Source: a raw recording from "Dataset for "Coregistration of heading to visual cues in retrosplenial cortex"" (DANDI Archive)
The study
The authors image calcium activity in posterior dysgranular retrosplenial cortex of awake, head-fixed mice inside a round, air-floated chamber with visual cues on its wall, asking how this cortex relates the sense of heading to visual landmarks. Other recordings differ in wall cues, in how heading changes, or in imaging axons instead of local neurons.

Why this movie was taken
It is one of many recordings, not selected for what it shows, from a series in which two sets of wall cues are swapped between recordings; this is the first set. Female mouse SKKS090 (Slc17a7-Cre, TITL-GCaMP6s) expresses GCaMP6s in excitatory neurons; brightening reports calcium rises from firing. A motor turns wall and floor around the mouse throughout the clip, in the first rotation block, lit according to the protocol. Heading starts at 136° and advances about 20° per second; full turns are completed at 18.0, 36.0 and 54.0 s. Cue positions are not recorded. One grayscale two-photon panel, about 650 µm wide (1.36 µm pixels); 150 frames, 0.4 s apart, 0–59.6 s, timed at 10 raw frames/s as in the paper (the file states about 20). Each frame averages four raw frames, cropped, slightly smoothed, with fixed contrast. Sideways motion was corrected; focus shifts and any bleaching remain.

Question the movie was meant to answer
Does the activity of individual neurons vary with heading relative to the wall cues, and is any such pattern repeated from turn to turn?

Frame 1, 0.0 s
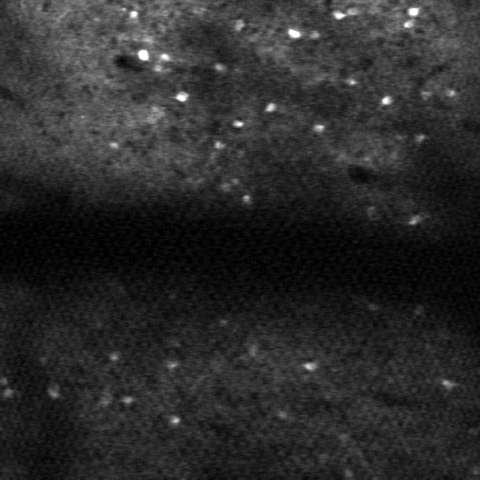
This is posterior dysgranular retrosplenial cortex, where excitatory neurons receive both visual input and head-direction signals. In other work, some retrosplenial cells fire at a preferred heading, and others respond to landmarks in particular positions. GCaMP6s binds the calcium that enters during spiking and brightens, then fades over about a second or more, so at 20° per second each burst should leave a trail spanning tens of degrees. Because the motor turns the wall and floor around a head-fixed mouse, heading changes relative to the cues without real head rotation, so vestibular head-turn signals should be largely absent and vision probably dominates. A heading-tuned neuron should brighten once or more per turn at the same headings, about 18 s apart.

At 136°, a few dozen scattered cell bodies stand out from a diffuse haze of neuropil, while most neurons that must lie between them are dim. One faint soma looks ring-like, as expected when the indicator is kept out of the nucleus. The wide dark band separating two cell-bearing territories is probably the shadow of a large surface vessel, and the small dark ovals are probably smaller vessels. A single frame cannot separate recent firing from high resting fluorescence, so tuning is still unknown.

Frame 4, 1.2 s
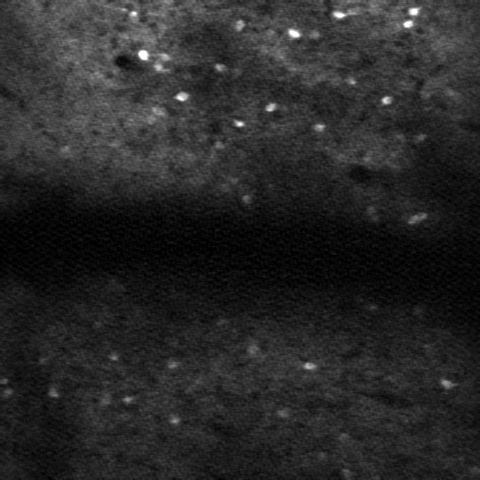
Several neurons dim as heading moves from 136° to about 160°, but only part of this looks like calcium falling after earlier firing. A small soma in the neuropil-rich territory fades step by step to less than half its starting contrast within 1.2 s, and one across the vessel shadow and one beside the small vessel near the brightest cell also decline. Smooth declines like these fit calcium being pumped out and released from GCaMP6s after firing slows. That firing would have preceded the first frame, so preferred headings, if any, cannot be read from the decay.

Other losses have a different shape. Several well-separated bright somata, on both sides of the shadow, hold or brighten until 0.8 s and then drop together by 1.2 s, which fits a small slip of the imaged plane better than cells falling silent in unison. Meanwhile one cell of a close pair brightens modestly while its neighbour stays bright, so this is no simple overall loss of signal. The steady bright cells may be firing persistently or simply have high resting fluorescence. With only 24° covered, heading tuning remains untested.

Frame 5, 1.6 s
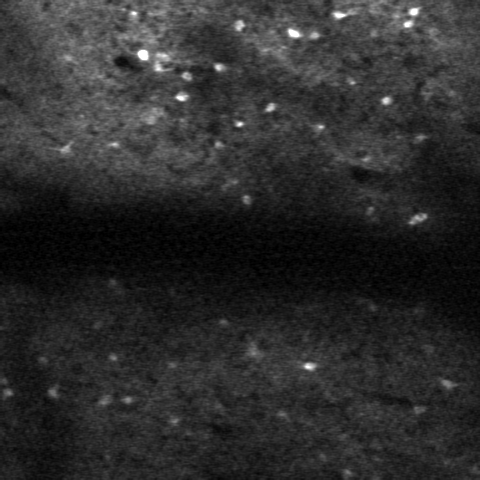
Several neurons appear within 0.4 s as heading moves from about 160° to 168°, but the tissue has probably also shifted in depth. A ring-like soma emerges beside a bright cell where almost nothing was visible before. Toward the vessel shadow, a faint cell now shows short processes, probably proximal dendrites, and a small neighbour brightens. GCaMP6s can rise this fast when a neuron fires a burst, so one or more of these cells may have just become active.

Against a purely neural explanation, widely separated cells change together. The close pair near the shadow gains internal detail, a small dark vessel profile changes shape, and several cells in the other territory fade while another brightens. Calcium cannot reshape a vessel, so axial brain movement probably contributes. The cells beside the brightest soma also recover, so the earlier dimming there may have been partly focus rather than calcium decay. These onsets cannot yet be assigned to a preferred heading; recurrence near 19.6 s would help decide.

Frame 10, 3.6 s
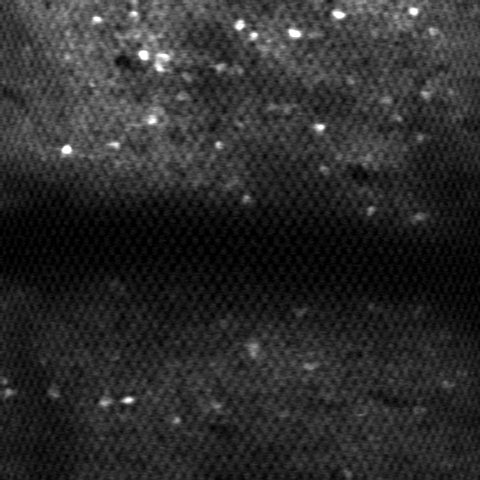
A few excitatory neurons start calcium rises as heading moves from about 168° to 208°, while a shared depth excursion dims or brightens many others. The clearest rise is across the vessel shadow, where one of two neighbouring cells holds steady until 2.8 s and then more than doubles by 3.6 s while the other changes much less. The cell whose short processes appeared earlier also climbs from 2.8 s to become one of the brightest somata, compatible with a burst.

The losses are less clearly neural. At least five bright, well-separated somata on both sides of the shadow, including the brightest one across it, fall in parallel from about 2.4 s to 3.6 s, while a few others gain over the same second. Parallel loss in scattered cells beside gains elsewhere is what refocusing produces, so GCaMP6s decay cannot be assumed for them, although some may also have slowed their firing. The lattice crosses even the vessel shadow, so it is probably electronic interference and obscures neuropil activity.

The single riser across the shadow is the best candidate for heading or landmark tuning; only recurrence around 20.8–21.6 s would support it.

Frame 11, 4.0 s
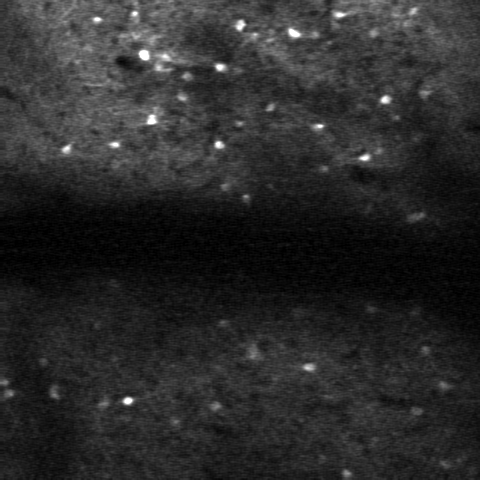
The imaged plane has probably moved in depth as heading passes from about 208° to 216°, so this abrupt change in visible neurons mixes refocusing with possible firing. A soma beside the small vessel near the shadow goes from nearly invisible to among the brightest, with a process that is probably a proximal dendrite. Another cell in that territory, and one across the shadow, also brighten sharply.

GCaMP6s can rise this fast, but the losses are harder to explain by calcium. A soma at the shadow's edge almost vanishes and a very bright distant one dims strongly within 0.4 s, quicker than this indicator usually decays. The nearby vessel profile also changes, and neuropil looks more finely textured, although loss of the interference lattice contributes to that. Several bright somata persist, so the shift was probably small.

The onsets therefore remain only candidate responses; recurrence near 22.0 s with a stable vessel outline would strengthen them.

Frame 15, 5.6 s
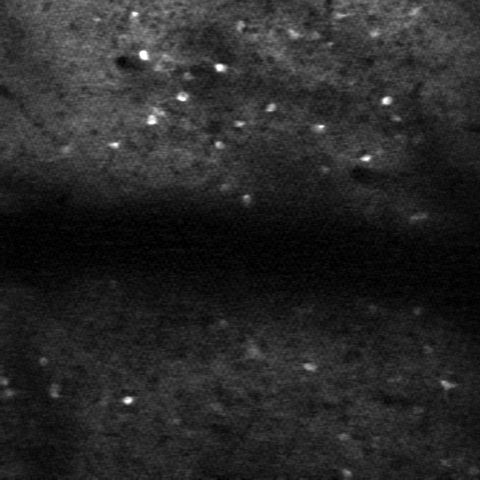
Individual excitatory neurons are changing activity in different directions as heading advances from about 216° to 248°. A soma with a dim centre, consistent with indicator excluded from the nucleus, brightens modestly until 4.8 s, then more strongly through 5.6 s. Its stepwise climb while nearby bright somata hold steady or fade makes a calcium rise likely. In contrast, a neuron nearer the vessel shadow stays bright until 4.8 s and then dims progressively, as expected if its firing has slowed and GCaMP6s is releasing calcium.

Not every change is clearly neural. Several cells, including one at the shadow's edge, lose most of their signal by 4.4 s, faster than this indicator usually decays. At 5.6 s, a cell across the shadow suddenly shows short processes, two other somata sharpen, and a small vessel profile darkens, so another depth shift probably contributes.

The ring-like soma is the best candidate here; recurrence around 23.2–23.6 s would support heading tuning.

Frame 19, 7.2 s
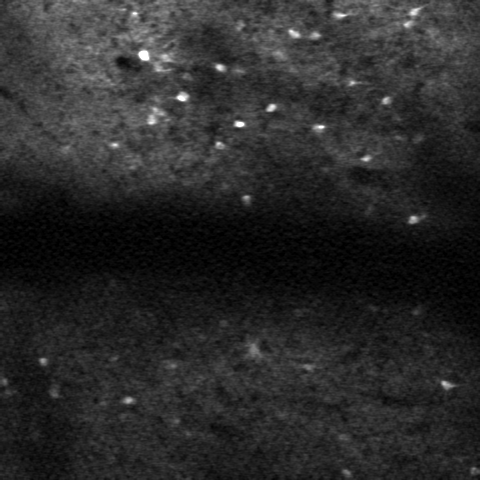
Different excitatory neurons are now gaining and losing calcium as heading advances from about 248° to 280°. In the territory with brighter neuropil, one small soma climbs step by step from dim to among the brightest, and a nearby neighbour rises more modestly. The climbing cell was also bright at the start and dimmed only after about 2.4 s, so this may be a return to its usual level as much as a new heading-related burst. Another soma in that territory fades progressively after 6.0 s, and across the vessel shadow the cell that began its rise near 3.2 s declines steadily from 5.6 s. Having risen, held and then fallen smoothly over several seconds, that cell gives a convincing single calcium transient. The ring-like soma stays bright and its centre looks less dark, so its calcium signal already spans a broad range of headings.

Some depth change probably persists. A small vessel profile near the shadow becomes paler and more elongated, and a cell at the shadow's edge changes from a faint streak to a rounded soma with a process, so focus may contribute to its brightening. The cell with the complete transient is the one to recheck a turn later, around 21–23 s.

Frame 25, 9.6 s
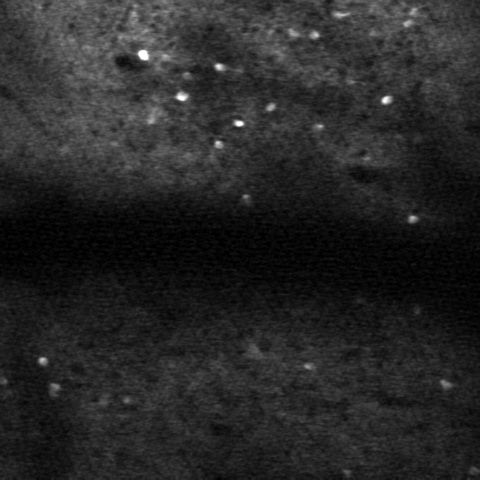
Two things seem to overlap as heading advances from about 280° to 328°: changes in individual neurons' firing and a probable depth shift between 8.4 and 8.8 s. Several well-separated cells, including a soma in the neuropil-rich territory and two neighbours across the vessel shadow, are dim at 8.4 s and brighten together by 8.8 s. Meanwhile, the shadow-edge cell loses its process and becomes a round soma. The small dark profile above the larger one near the shadow, probably a second vessel, is present before and after, so it gives no sign of a large move.

The two risers across the shadow are the better firing candidates, since both stay well above their earlier level and one was barely detectable before. One neuron beyond the small vessel fades until 8.4 s, then brightens past its starting level and stays bright; a fresh calcium rise is plausible, but its onset coincides with the shift. Another soma nearby fades progressively after 8.4 s, compatible with GCaMP6s decay, though it could also be leaving focus. Three of the brightest somata remain bright, so high resting fluorescence or sustained firing remains possible for them. The risers should be rechecked around 26.8–27.6 s.

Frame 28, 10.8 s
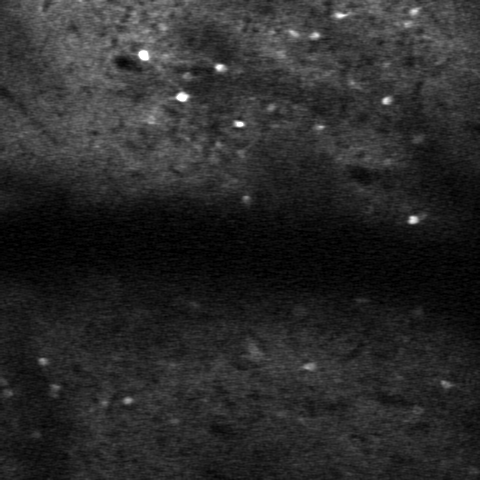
Individual excitatory neurons keep changing in opposite directions as heading advances from about 328° to 352°. The strongest gain is in the neuron at the shadow's edge, past the small vessel, which doubles its signal in steady steps and by 10.4 s shows a short process, as expected when sustained firing loads the soma and its proximal dendrite with calcium. In the neuropil-rich territory, two somata fade step by step over 1.2 s, one nearly into the neuropil, while a very bright cell between them stays bright. That gradual, selective loss fits GCaMP6s releasing calcium after firing slows.

Across the vessel shadow, the cell that had the large transient around 3–7 s climbs again from a low level, another brightens more modestly and a third dims. A thin, probably dendritic, process also emerges elsewhere by 10.8 s with a faint soma at its base, which could be the start of a calcium rise in that cell as well as slight refocusing. Because the cell across the shadow has now brightened at two different phases of one turn, it cannot be tuned to a single heading. It and the shadow-edge cell should be rechecked around 28.0–28.8 s; one pass cannot establish tuning.

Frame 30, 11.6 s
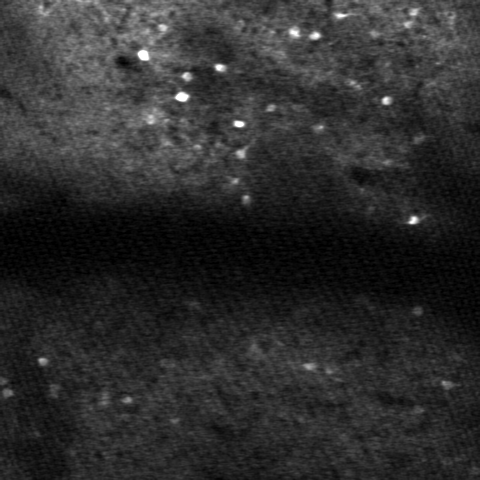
Several excitatory neurons brighten together as heading passes from about 352° through 0° to 8°, probably from a mix of new firing and slight refocusing. In the neuropil-rich territory, a faint soma between very bright neighbours climbs in two steps, while those neighbours barely change. A second soma, nearer the shadow, also rises stepwise at the base of the thin process seen at 10.8 s, supporting that process as its dendrite. Both fit calcium building up during a burst.

Other cells gain signal mainly at 11.6 s, including one of a distant bright pair. Across the shadow, one soma near its edge becomes clearer and a small neighbour emerges beside a bright cell, while another soma fades gradually. Such scattered gains could reflect shared input, but a fine process beside one very bright soma appears at 11.2 s and is gone by 11.6 s, and the dark vessel profile nearby shrinks, suggesting depth movement. The two stepwise risers are the candidates to recheck around 29.2–29.6 s.

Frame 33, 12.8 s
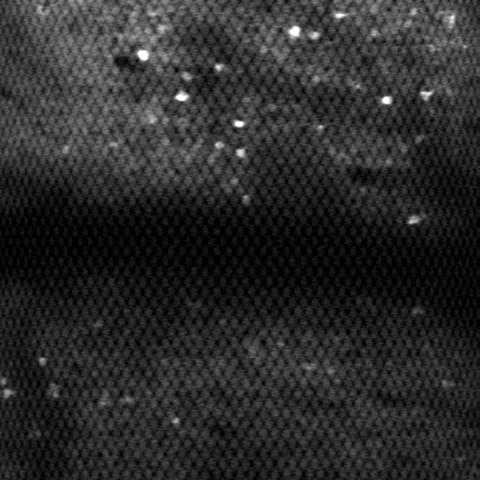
A group of excitatory neurons switches on almost together as heading advances from about 8° to 32°, while others diverge. The soma at the base of the thin process brightens further to a peak near 12.4 s, about 24°, supporting its earlier rise as a real burst. At 12.0 s a small soma nearer the vessel shadow goes from background to clear, and across the shadow another small soma more than doubles by 12.4 s. Far from the shadow, a neuron that is barely detectable at 12.0 s is bright by 12.4 s, with a short process that is probably dendritic. In the distant bright pair, one member brightens by 12.0 s and stays very bright while its neighbour fades, so this is not a uniform brightness change.

Near-simultaneous onsets in cells hundreds of micrometres apart could reflect a shared visual input as a cue reaches a particular place in view. The neuropil also brightens slightly around 11.6–12.0 s, as common input would predict. Slight refocusing may contribute: the shadow-edge cell drops abruptly at 12.4 s, and the returning lattice hides fine structure, including the thin process, at 12.8 s. The whole group should be rechecked around 30.0–30.8 s.

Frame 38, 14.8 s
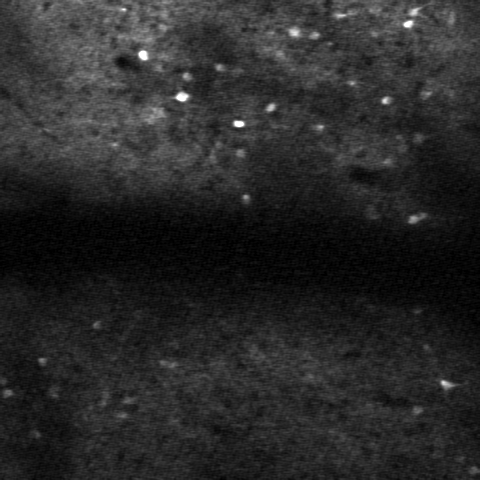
The active set of excitatory neurons turns over again as heading advances from about 32° to 72°. Across the vessel shadow, a faint soma climbs over nearly the whole interval to become that territory's brightest cell, with tapering, probably dendritic, processes; this gradual gain is the best evidence here for calcium building up during firing. In the neuropil-rich territory, a soma beyond one of the steadily bright cells and a distant one both double or more in a single step at 14.4 s. Several other separated cells lose signal in that same 0.4 s, so refocusing probably sets the timing of those two steps even if the cells are active.

Meanwhile, the soma at the base of the thin process falls smoothly to about a third of its peak, and the small soma across the shadow that brightened near 24° fades almost away. Both fit GCaMP6s decay after bursts spanning a limited heading range. The brighter member of the distant pair weakens too, as does the distant cell with a short process. The thin process is visible again at 13.2 s, so the lattice probably hid it at 12.8 s. The gradual riser should be rechecked around 31.2–32.8 s.

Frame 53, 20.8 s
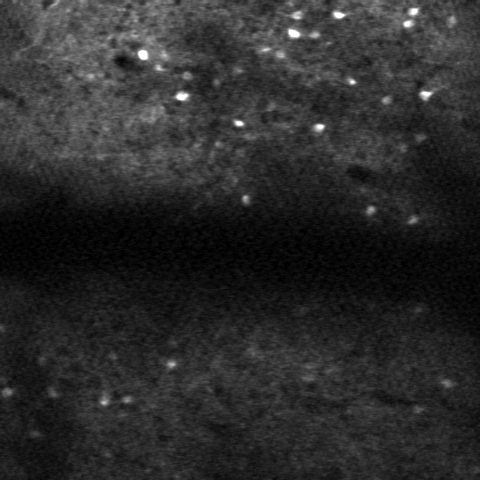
The first full turn ends at 18.0 s, and different excitatory neurons become active as heading moves from about 72° to 192°. One soma in the neuropil-rich territory peaks near 16.0 s and then fades, while the process-bearing cell across the vessel shadow declines over several seconds. That is slower than GCaMP6s decay alone, so its firing probably tapered off rather than stopping.

From 18.8 s, several cells climb through 20.0 to 20.8 s. One near the middle of the territory goes from faint to very bright by 19.6 s, though it was not detectable at the same heading in turn one. A cell with a short process farther out brightens too, as does a soma at the shadow's edge, while another fades out. Staggered, selective gains favour calcium buildup. The vessel profile becomes more compact and fine processes appear far away, so slight refocusing may contribute.

This phase overlaps the rises seen in turn one. Across the shadow, one of two neighbours brightens by 20.8 s, but it is the other member of the pair, some 30 µm from the cell that rose at 3.2 s, which stays weak. That is not a repeat, and these bursts so far look tied to the moment rather than to heading.

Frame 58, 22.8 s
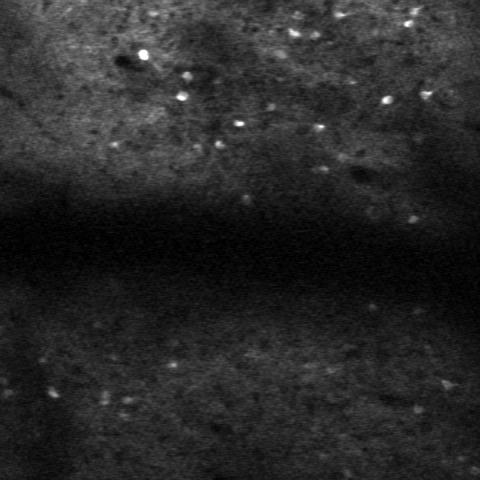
Axial brain movement is mixing with real firing as heading advances from about 192° to 232°. By 21.6 s, a soma near the shadow's edge, one farther into the neuropil-rich territory and one bright cell near the middle dim together; most partly recover at 22.0 s, then weaken again. The outline of the small vessel near the shadow stretches at 21.6 s and returns, so these reversals are mainly refocusing.

Other neurons probably do gain calcium. Across the shadow a soma more than doubles by 21.2 s and stays near that level at 22.0 s, when the earlier plane largely returns.

A soma beside the small vessel also emerges near 200° and holds, but it lies more than 50 µm from the bright candidate seen near 216° in turn one, so it is a different neuron. That earlier cell shows no rise at all on this pass. Its large, smoothly decaying transient in turn one was therefore a single event at this heading so far, which argues against reliable heading tuning for that cell, unless it has moved out of the plane.

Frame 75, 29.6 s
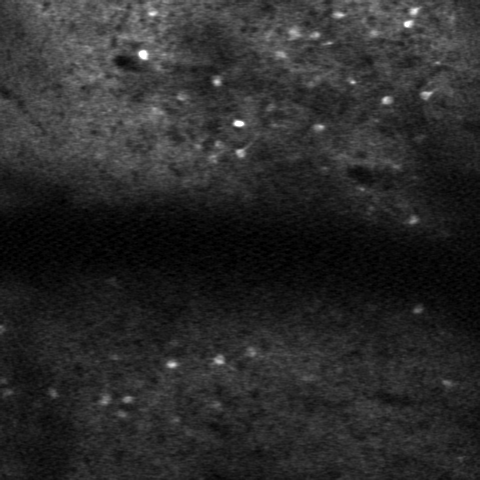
The clearest sign so far that a firing pattern repeats comes as heading advances from about 232° to 8°, completing a second pass through this range. A neuron nearer the vessel shadow, not discernible at 28.4 s, climbs through 29.2 s and is bright by 29.6 s with the same thin, probably dendritic, process. It occupies the same place as the process-bearing soma that rose near 8° in turn one, 18 s earlier, so the same visual scene or heading may be driving it again. The shadow-edge cell also brightens near 28 s, roughly a turn after its climb at 10–11 s.

Other candidates do not repeat. The ring-like soma, which rose near 248° in turn one, is already bright at 22.8 s and only declines. Across the shadow, a soma climbing from 28.4 s was silent at this phase of turn one, so its burst is new. Another there is bright at 24.0–25.2 s and weaker by 26.4 s.

The vessel near the shadow looks more elongated at 29.6 s than at 22.8 s, so refocusing could add to these gains. Yet a stepwise rise through several frames, filling a dendrite as well as a soma, favours calcium.

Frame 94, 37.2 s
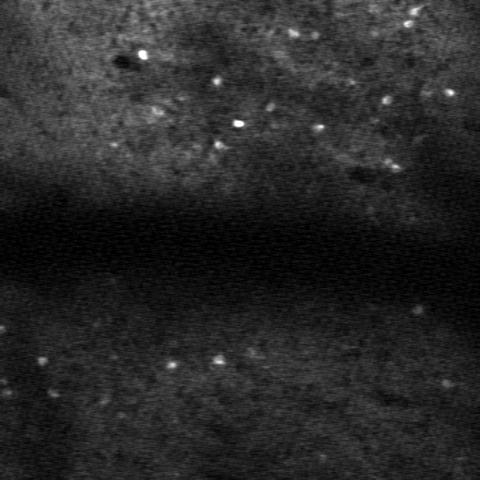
Evidence that the same excitatory neurons fire at the same phase of successive turns grows as heading advances from about 8° to 160°, with the second turn ending at 36.0 s. The soma with the thin process peaks at 30.0 s, dims by 32.0 s and is nearly lost by 33.6 s, so its decay as well as its rise falls about 18 s after turn one. It has company. At 30.0 s, about 16°, the small soma nearer the shadow steps up again exactly one turn after 12.0 s, the distant cell with a short process brightens strongly, and the small soma across the shadow rises modestly. A smaller soma beside the thin-process cell also brightens but stays bright.

Other neurons follow different courses. Across the shadow a cell peaks near 32.0 s and remains active, although it was silent in turn one. A distant soma climbs steeply from 35.2 to 36.4 s at 120–144°, a heading at which it was dim a turn earlier. One beside the small vessel is brighter by 34.8 s, and the shadow-edge soma fades.

The vessel looks similar at 29.6 and 34.8 s, so a depth shift alone poorly explains the loss of the thin-process soma. Shared landmark or heading drive is more plausible, alongside activity that does not follow the turns.

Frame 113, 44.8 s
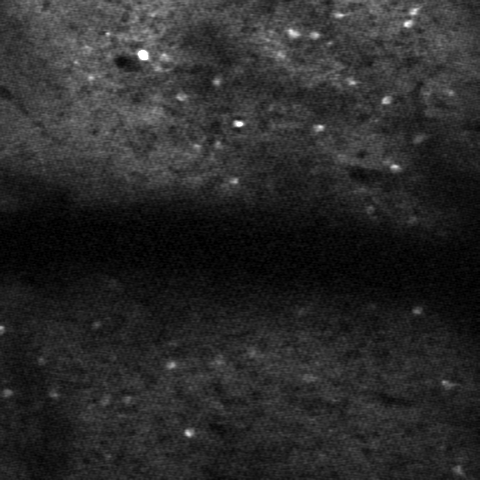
Different excitatory neurons take over as heading advances from about 160° to 312° in the third turn. Far across the vessel shadow, a soma not visible at 37.2 s is faint at 38.4 s, bright by 39.6 s, strongest near 41.2 s and still bright at 44.8 s. Its stepwise climb while neighbours fade favours calcium buildup, and continued firing must outlast GCaMP6s decay. The cell stayed dark through the whole of the first two turns, including these headings, and lies roughly 90 µm from the cell that rose across the shadow near 200° in turn one. This long burst is therefore a new event, not a repeat, and something besides heading must have called it up.

Another cell there and one in the neuropil-rich territory decline over several seconds, suggesting firing that tapers. Near the shadow's edge, a soma emerges by 43.6 s and strengthens.

Brief excursions continue: near 41.6 and 43.6 s many separated cells change together for a frame and then recover, which is movement of the plane rather than firing. They do not account for a rise that lasts more than five seconds in one cell.

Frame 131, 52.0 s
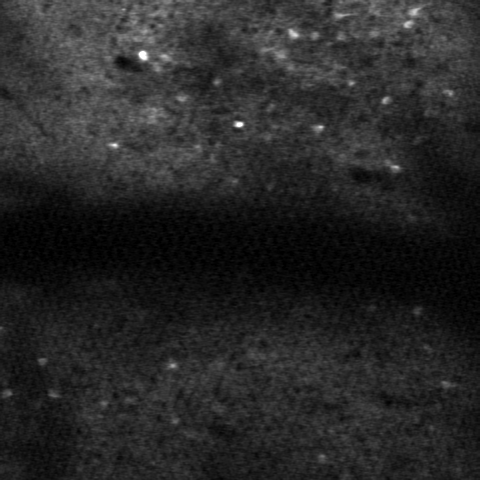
A small group of excitatory neurons repeats its rise for a third time as heading advances from about 312° through 0° to 96°. Across the vessel shadow, the small soma that brightened near 24° in turn one and weakly in turn two climbs from 47.2 s to a peak at 48.8 s, about 32°, then fades over two to three seconds. In the neuropil-rich territory, the small soma nearer the shadow steps up at 48.4 s, 18 s after its last step, and rises again to peak near 51.2 s. The thin-process soma brightens only faintly, to about a fifth of its turn-one peak, but at the same phase. Several other cells rise too, with few falling, as expected if a shared input arrives at this view; a small turn-locked movement could still contribute.

Not everything fits that phase. The ring-like soma brightens abruptly at 47.6 s and stays bright to 49.6 s, without such a rise at this phase earlier. The soma at the shadow's edge peaks near 48.4–48.8 s and fades, although it was silent in turn two. The long burst across the shadow that began near 38.4 s dies away. Refocusing still contributes: the larger vessel profile changes shape and distant somata show fine processes at 52.0 s.

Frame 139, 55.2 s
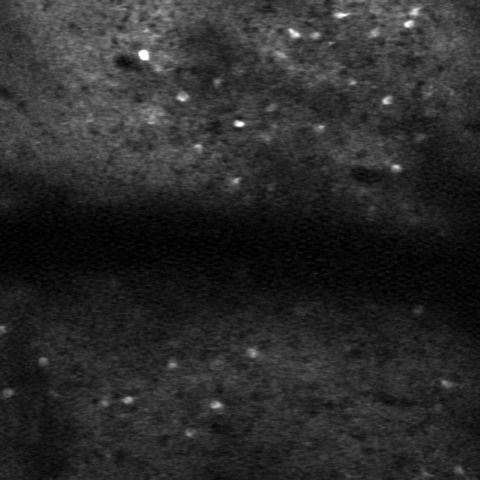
Axial movement and probable firing changes overlap as heading advances from about 96° to 160° and the third turn ends at 54.0 s. In the neuropil-rich territory, a soma toward the vessel shadow fades from 52.0 s and is almost lost by 54.8 s, a gradual decline that fits firing slowing while GCaMP6s releases calcium.

Several separated neurons brighten at 54.0 s, weaken at 54.8 s and recover at 55.2 s, including one between the steady bright cells, one nearer the shadow and two across it. Others are clearest at 53.6 and 54.8 s instead, so the plane is probably moving back and forth; these gains are not clean onsets.

The best firing candidate lies across the shadow: a soma faint at 54.0 and 54.8 s is bright by 55.2 s, although its jump coincides with the refocusing. The two steadily bright somata persist, arguing against a general loss of signal. With only part of a fourth turn left, this interval adds little secure evidence for tuning.

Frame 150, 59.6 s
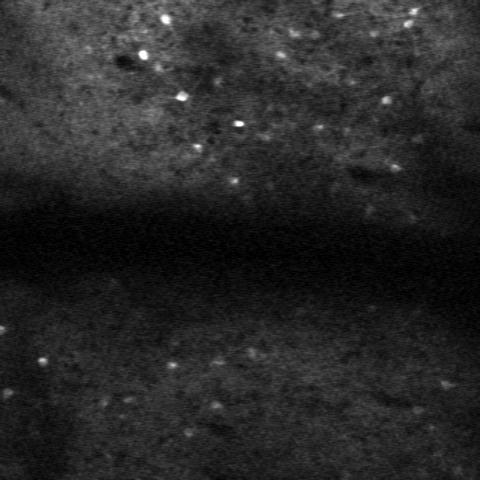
Some excitatory neurons probably change their firing as heading advances from about 160° to 248°, around a brief depth excursion. At 56.0 and 56.8 s, a soma by the vessel shadow and two at the far edge across it appear, while several others weaken. By 57.6 s most of these changes have reversed, so they are mainly refocusing.

The best firing candidate lies beyond the brightest soma: it flickers modestly from about 57 s and then roughly doubles to very bright at 59.6 s, with the nearby vessel unchanged. It reaches this level near 248°, but it lies about 110 µm from the ring-like soma that brightened there in turn one and stayed dark at this heading in earlier turns, so it is not a repeat. The ring-like soma is itself bright again, yet it was fading at this heading in turn two and dim in turn three. A distant soma brightens by 58.8 s and stays bright as a neighbour fades over several seconds, fitting separate calcium rise and decay.

Overall, individual neurons vary at different phases of rotation, but most bursts are not repeated at the same heading. The exception is a small group that rises near 8–24° on every pass. Axial movement is frequent, though its brief excursions do not recur with the turns.

